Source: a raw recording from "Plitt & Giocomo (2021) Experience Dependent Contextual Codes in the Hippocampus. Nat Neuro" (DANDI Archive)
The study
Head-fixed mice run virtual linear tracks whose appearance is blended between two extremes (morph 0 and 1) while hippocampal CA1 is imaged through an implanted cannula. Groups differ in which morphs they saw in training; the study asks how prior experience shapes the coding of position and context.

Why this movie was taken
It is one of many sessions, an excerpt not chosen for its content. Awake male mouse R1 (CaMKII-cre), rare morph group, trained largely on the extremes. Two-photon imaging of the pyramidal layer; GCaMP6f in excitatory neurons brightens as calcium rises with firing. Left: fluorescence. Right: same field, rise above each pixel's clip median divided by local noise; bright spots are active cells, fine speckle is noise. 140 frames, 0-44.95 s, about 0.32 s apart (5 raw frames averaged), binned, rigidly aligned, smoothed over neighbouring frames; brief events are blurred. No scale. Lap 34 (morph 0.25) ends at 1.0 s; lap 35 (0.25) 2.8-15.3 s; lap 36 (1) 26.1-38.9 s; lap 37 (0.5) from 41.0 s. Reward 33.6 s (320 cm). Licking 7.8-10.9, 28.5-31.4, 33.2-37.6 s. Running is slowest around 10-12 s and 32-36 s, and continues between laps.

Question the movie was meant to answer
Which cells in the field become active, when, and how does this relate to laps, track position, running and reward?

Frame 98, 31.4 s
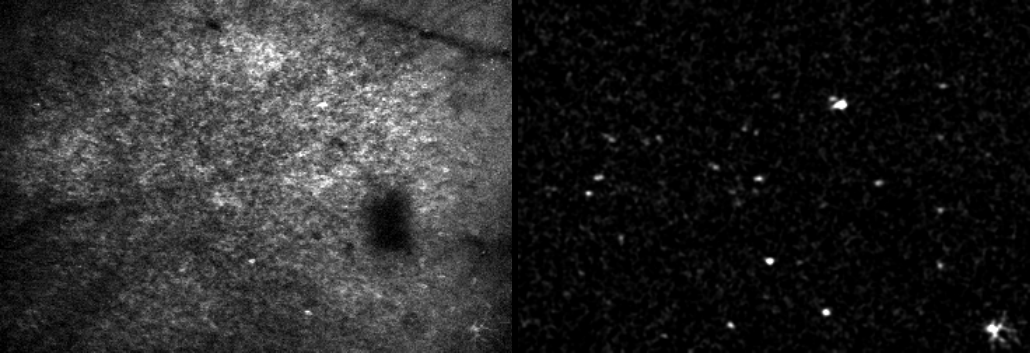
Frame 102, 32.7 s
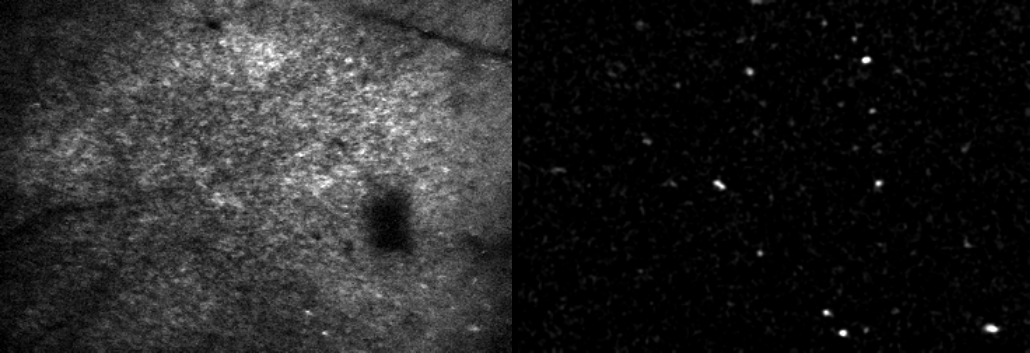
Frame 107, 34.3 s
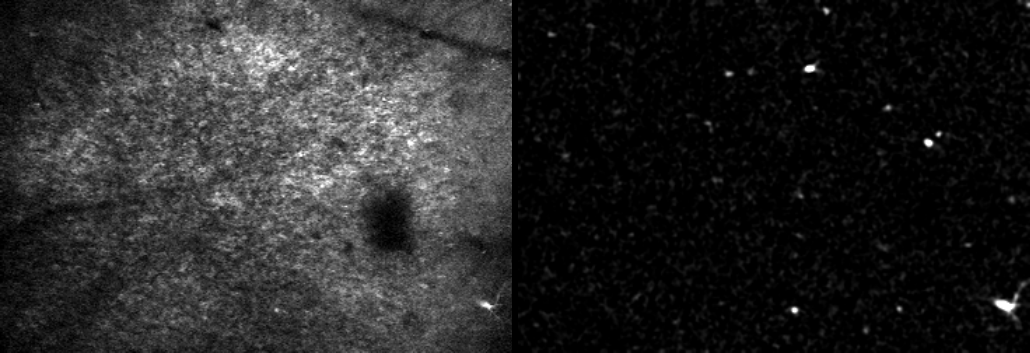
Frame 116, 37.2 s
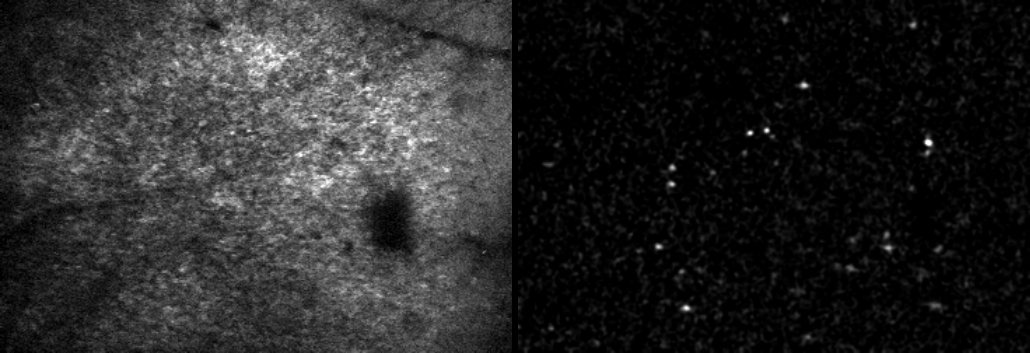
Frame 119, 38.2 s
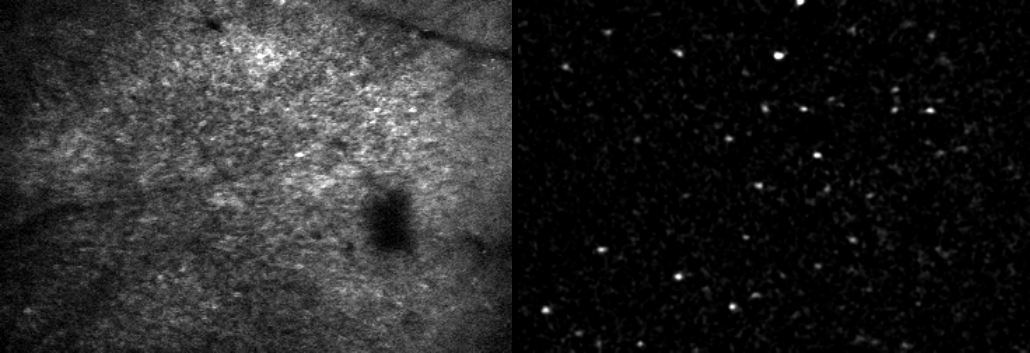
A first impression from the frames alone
Dendrite-filling events in two adjacent cells on the approach to, and during, the reward stop: candidate plateau potentials. Seen: the first corner cell fills its processes at 31.4-32.0 s. A different adjacent cell fills its own from about 33.0 s and stays bright with processes through 34.6 s, while most cells in the sheet light only as small compact spots. The second event begins before reward (33.6 s), so delivery did not start it. The corner shows no comparable event in the frames from lap 35's slow, licking stretch (10.0-12.6 s), a lap with no listed reward. Known: in CA1, long dendritic plateau potentials load dendrites with calcium and can create a new place field within one or a few laps. Inference: these could be plateau or complex-burst events, so the movie may have caught place-field formation near the reward site. An ordinary strong burst in cells whose dendrites happen to lie in the imaging plane would look the same.

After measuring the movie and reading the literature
Two neighbouring neurons light up, branches included
As a mouse slowed and stopped near a reward, two neighbouring brain cells at the corner of the imaged field lit up one after the other, branches included, but this 45-second clip cannot tell ordinary strong firing from the special events that create place memories.

What cannot be tested comes first. There is no voltage record, no anatomical stack and no later morph 1 lap, so neither a plateau nor a new place field can be shown here.

What is seen: two neighbouring neurons in the lower corner of this CA1 field light up one after the other, processes included, as the mouse slows and stops near reward. The branches are in raw fluorescence; frame averaging and smoothing blur the timing but could not draw them. Cell A glows from 30.7 s and peaks at 32.0 s. Cell B starts at 33.0 s, before reward at 33.6 s, and keeps its processes bright to 34.6 s. Each soma peaks at about 36 times the noise and is otherwise silent in this 45 s excerpt, including lap 35's slow, licking stretch. Texture matching excludes a focus shift.

Are the events unusual? Their height is not: compact somata match them. Cell B is long, at the 99th percentile of 318 sources; A is at the 90th. The branches do set them apart. None of 13 comparison in-layer cells, the next brightest, shows any, although A's processes added artificially to the same places would have been detected in 12 of 13. Either the in-layer cells' processes leave the plane, or their dendrites did not take part in the same way.

I favour the first, ordinary strong firing in cells whose processes lie flat, at about 55%. Weaker events occur in the same corner between laps, one isolated cell in another mouse fills its processes while running, and such events are common in a third. The evidence against it is real: sparse surroundings did not predict visible branches (1 of 8 bright cells), B is long, and A's processes slightly lead its soma, though faster calcium kinetics in thin processes would give the same lead (PMC9795003). A plateau in at least one cell stays at about 37%.

Field formation is untested and I put it at about 5%. In a second R1 movie of the same field both cells are silent on a rewarded morph 1 lap, though that corner is shadowed; this says nothing of what followed.

The nearest paper I opened, PMC12483510, finds that large CA1 events often form no field and that somatic imaging cannot confirm plateaus. Plateau-driven plasticity near reward is an established proposal (PMC9668747). What is left here is a clear picture of a known kind of event in two cells. The source paper could not be opened.

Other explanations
1. Plateau or complex-burst event in at least one cell (about 37%; taken as exclusive of an ordinary burst). For: B's duration, filled processes, silence before, slow licking approach, no processes in 13 equally or nearly equally bright in-layer cells, A's processes leading. Against: soma height is not exceptional; A's width is at the 90th percentile; no voltage; apical tuft not seen; geometry could explain the branches.

2. Plateaus that founded place fields near reward (about 5%, a subset of 1). For: silent before in the clip and in the same field in rec_15970434. Missing: any later morph 1 lap; lap 37 is morph 0.5 and only at 214 cm at 44 s.

3. Movement, focus, display artefact or astrocytes (together about 5%). Against: flat texture match, raw-panel branches, process decay in about 0.6 s.

The remaining 3% is other causes. Two separate questions, not in that sum:

Cell type: non-pyramidal cells such as horizontal stratum oriens interneurons with leaky expression (about 15%). For: A is multipolar with in-plane processes; such interneurons are imaged with soma and dendrites in one plane (PMC6428725). Against: CaMKII-cre, and silence through about 30 s of mostly running.

Prior tuning: the cells already had morph 1 reward-approach responses (about 25%). Against: no response in the morph 1 lap of rec_15970434 (shadowed, other session). Earlier laps in the main clip are morph 0.25, so silence there may only reflect context.

Coupling between A and B cannot be separated from chance with one sequence.

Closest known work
NEAREST OPENED: PMC12483510 (passages read). Two-photon somatic calcium in CA1 during virtual corridors with a reward zone. Same: large calcium events on laps to reward. It finds that in about a quarter of sessions field-forming transients could be matched with larger ones that formed no field, and says somatic imaging cannot confirm dendritic plateaus. Left as new here: only that processes are visible in two neighbouring cells in sequence at one reward approach, an image and not a new principle.

PMC9668747 (passages read): plateau-driven plasticity proposed to build the CA1 over-representation of reward, related to low speed. Differs: field formation and pharmacology over sessions.

PMC13247236 (passages read): large plateau-like CA1 events (above 10 SD); licking raised their rate but lowered success in forming odor fields. Differs: odor task, somatic. A and B pass a nominal 10 SD height, but so would many compact cells here, and my noise unit differs from theirs.

PMC13475495 (passages read): soma and apical dendrite calcium in navigating mice; putative plateaus only occasionally induce fields. Differs: CA3.

PMC6428725 (passages read): oriens/alveus interneurons in awake mice with soma and dendrites in one plane. Differs: targeted interneurons.

PMC9795003 (abstract passage): faster calcium rise in dendrites than soma, in culture.

PMC10153397: search abstract only, not opened. Sheffield and Dombeck 2015: recalled, untested; the id I tried was not in the collection.

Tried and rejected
'Branches track cell location' as a general rule: withdrawn. Only 1 of 8 sparse bright cells passed the branch test. The annulus measure is crude: it also responds to active neighbours, and the R3 branched cell did not enter the bright list.

In-layer background hides processes: rejected for 12 of 13 cells by injection; the 13th (211,276) had too variable a background. The injected template is A's processes within 22 px, added at full strength.

Dendritic initiation in A: not adopted (one-frame lead, smoothing, faster thin-process kinetics). Late negative values of process minus ring are ring contamination by B.

Exceptional amplitude: rejected. Focus shift: rejected.

Same-field test, rec_15970434: registration 0.90; both cells silent, maximum 2.5 and 2.4 MAD. A shadow lowers the corner from 59 to 23 in brightness and from 5.7 to 2.6 in texture contrast; texture correlation there stays 0.67-0.75. Scaling by contrast, an A-sized event should still give over 50 units against noise 2.5. Session order is not in the record I read.

F3 large-event onsets: 23 of 59 in slow bins against 13.4 expected. Favours a link to slowing, but post hoc, clustered at one stop, with a field-wide diffuse change at frames 105-106, another mouse and another virus; not used.

Area screen: finds A and B as the largest two in the main movie but misses the R3 cell, so it undercounts.

